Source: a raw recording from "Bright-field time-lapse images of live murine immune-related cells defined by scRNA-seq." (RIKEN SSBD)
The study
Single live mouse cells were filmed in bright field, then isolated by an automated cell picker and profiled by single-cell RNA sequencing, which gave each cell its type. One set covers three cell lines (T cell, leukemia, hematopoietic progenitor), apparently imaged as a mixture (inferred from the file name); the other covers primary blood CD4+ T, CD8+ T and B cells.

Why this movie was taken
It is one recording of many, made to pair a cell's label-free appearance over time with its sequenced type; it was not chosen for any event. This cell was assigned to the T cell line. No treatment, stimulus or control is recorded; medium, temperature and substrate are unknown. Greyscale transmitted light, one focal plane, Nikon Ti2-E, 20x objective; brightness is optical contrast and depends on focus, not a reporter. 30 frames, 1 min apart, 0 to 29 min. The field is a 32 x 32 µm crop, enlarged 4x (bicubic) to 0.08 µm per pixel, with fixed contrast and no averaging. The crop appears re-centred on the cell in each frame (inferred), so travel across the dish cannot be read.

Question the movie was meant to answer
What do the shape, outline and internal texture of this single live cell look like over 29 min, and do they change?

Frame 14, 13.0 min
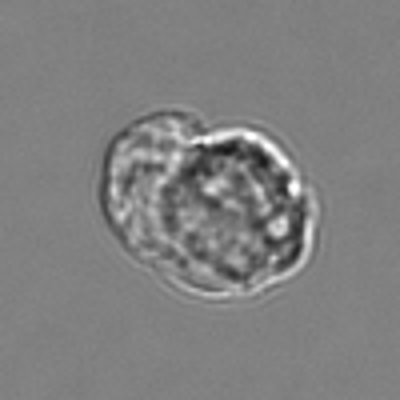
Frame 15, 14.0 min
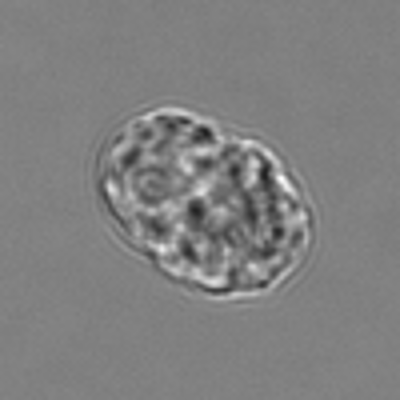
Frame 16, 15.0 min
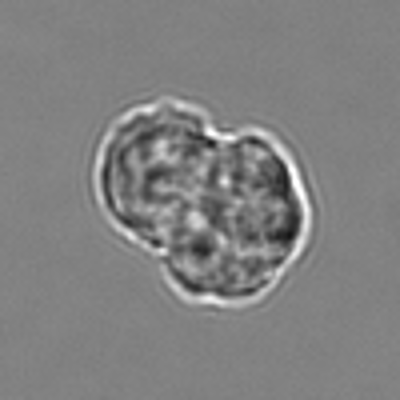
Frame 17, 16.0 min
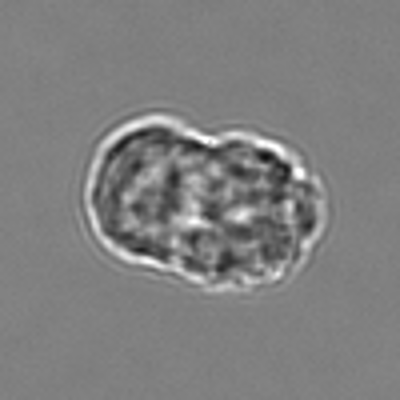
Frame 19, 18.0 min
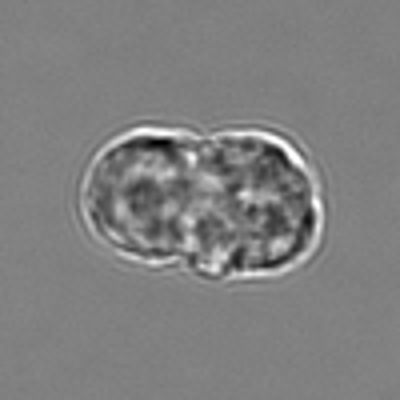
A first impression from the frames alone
A single notch lasts about ten minutes and appears to travel along the cell while the lobe beyond it grows to half the cell. Seen: most bulges last one or two frames, but a notch on the same flank is recognisable in nearly every frame from 11 to 21 min. By eye it lies about a third of the way along the cell at 11-12 min, near the middle at 13-19 min, and slightly past the middle at 20-21 min, with a faint gap at about 60% at 22 min. The part beyond it grows from a lobe about 7 µm wide to a near-equal half at 18 min. The edge is fairly evenly bright from 15 to 22 min, and the stretched outline is compatible with little volume change if depth roughly equals width, so tilt alone is a poor explanation. Established: crawling lymphocytes can show a constriction ring past which the cell body flows. Inference: the waist may be a long-lived contractile constriction with cytoplasm moving through it, rather than an attempted division or a series of unrelated contractions. The notes treat the waist as coming and going and do not describe a drift in its position. The crop is re-centred, so the movie cannot show whether the constriction stayed fixed in the dish while the cell passed through it.

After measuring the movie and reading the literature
A T cell's lasting dent travels with it
In 1 of 6 filmed mouse cells, a dent in the side of a lengthening T-line cell lasted about nine minutes and moved along with the cell near its middle, so that dent was not at a point fixed in the dish through which the cell squeezed.

What cannot be tested comes first. Nothing is labelled and there is one focal plane, so no measurement here shows a contractile ring, and flow through the waist before 18 min is untested. Everything concerns one episode in one cell.

The lasting notch is real. A concavity on the upper flank forms an unbroken chain from 14 to 22 min at the strictest linking radius and from 13 or earlier at looser ones, longer than any of 200 shuffles at each radius. The last frame is weak. Meanwhile the cell lengthens to about 22 µm and stays above an aspect ratio of 1.4 for nine frames; none of five other cells does so for more than two. Persistence alone is less special: another T-line cell keeps a concavity beside a bleb-bearing end for 7-8 frames.

The drift is weak. The notch lies at 0.37-0.40 of cell length at 13-15 min and 0.46-0.51 at 16-21, flat over the later period although a small slope remains over 13-22. The change is one step as the fitted axis turns by 24°. The one-third start rests on choosing one of several dents at 12 min. The lobe reaches about half the area, then shrinks, and steady growth is absent when the cut joins the notches on both flanks.

A fixed background surviving the crop restores field positions. The upper notch travels 8 µm at 1.01 ± 0.06 µm/min beside a centroid moving at 0.85 ± 0.05, so it is not fixed in the dish. From 18 to 21 min the texture of both lobes moves with it; at 21-22 min the front texture does not. The lower dent also disagrees, holding still from 15 to 19 min before weakening.

Could processing have made this? Nothing was averaged, and the crop does not alter shape; enlargement smooths over 0.3 µm, far below the lobes. A single-plane outline could mimic part of the waist if the cell is bent or tilted. If the background belongs to the camera, stage error remains, but a still cell on another plate moves a median 0.2 µm per step. One-minute sampling could hide replaced dents.

Afterwards the left lobe collapses and the cell returns about 6 µm. The excursion is no more persistent than shuffled steps. A reversible two-lobed episode is likeliest; a belt or a gap between bulges both fit. Belt-like squeezing is known in fly fat body cells and zebrafish stable-bleb cells. No source paper was found.

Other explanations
1) Gap between two pressure-driven bulges, no contractile band: about 0.25. For: flank dents behave independently; the left lobe has its own small neck at 23 min; bulging throughout. Not separable here without a label.
2) Ring sweeping along the cell with cytoplasm moving through it (first reader): about 0.1. For: position rises from 0.37-0.40 to 0.46-0.51, area ahead from 0.32-0.36 to about 0.45, small positive slope over 13-22 min; front and rear textures differ by 1.0 µm at 21-22 min. Against: one step with the axis turn, flat for six frames, no steady trend with the notch-to-notch cut, lobes moving with the notch at 18-21 min. Before 18 min it could not be tested.
3) Rolling of an already bent cell: about 0.08. For: tilted dark-edged views at 13 and 25-29 min, axis turns. Against: growing length and evenly focused edge at 15-22 min.
4) Constriction fixed in the dish: about 0.04. For: lower dent holds x for 15-19 min. Against: upper notch moves 8.1 µm.
5) Failed division: about 0.02. Waist stays about 11 µm and the shape reverses.
6) Cropping or frame artefact: about 0.01.

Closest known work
Nearest, PMC12148041 (opened, passages read): swimming Drosophila fat body cells; actomyosin waves travel to the rear, cells cycle between elongation and rounding, and actin bundles cause 'belt-like squeezing of the cell centre'. Same: mid-cell squeezing and elongation then rounding. Differs: labelled fly cells; here one unlabelled mouse T-line cell. Left as new: only the measured position of a lasting dent in this cell type, near mid-length and moving with the cell.
PMC4328143 (opened, passages read): zebrafish stable-bleb cells with cortical tension acting as a 'belt-like constriction unit'. Same: lasting waisted shape. Differs: stable polarity, migration in confinement; here it reverses.
PMC7028084 (opened, passages read): Arp3-depleted T cells with transient balloon-like blebs at the front; no lasting waist in the passages read.
PMC9763939 (opened, passages read): confined amoeboid B-leukemia lines with uropods; no waist in the passages read.
PMC3913557 (search abstract only): equatorial actomyosin elongates Ciona notochord cells without division.

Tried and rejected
Convex-hull notch depth was unstable on low-contrast frames; contour curvature replaced it. Directed migration: largest 8-min displacement 9.2 µm, p = 0.19; seven-turn persistence p = 0.23; not claimed. Whole-interior texture matching works at 19-21 min but is near its runner-up before (positive control, the still cell, gives 14.6-19.0 against 3.0-6.0). Lobe-by-lobe matching is usable only from about 18 min, and weakly. Volume from a circular cross-section is too noisy between frames, so constant volume is untested.

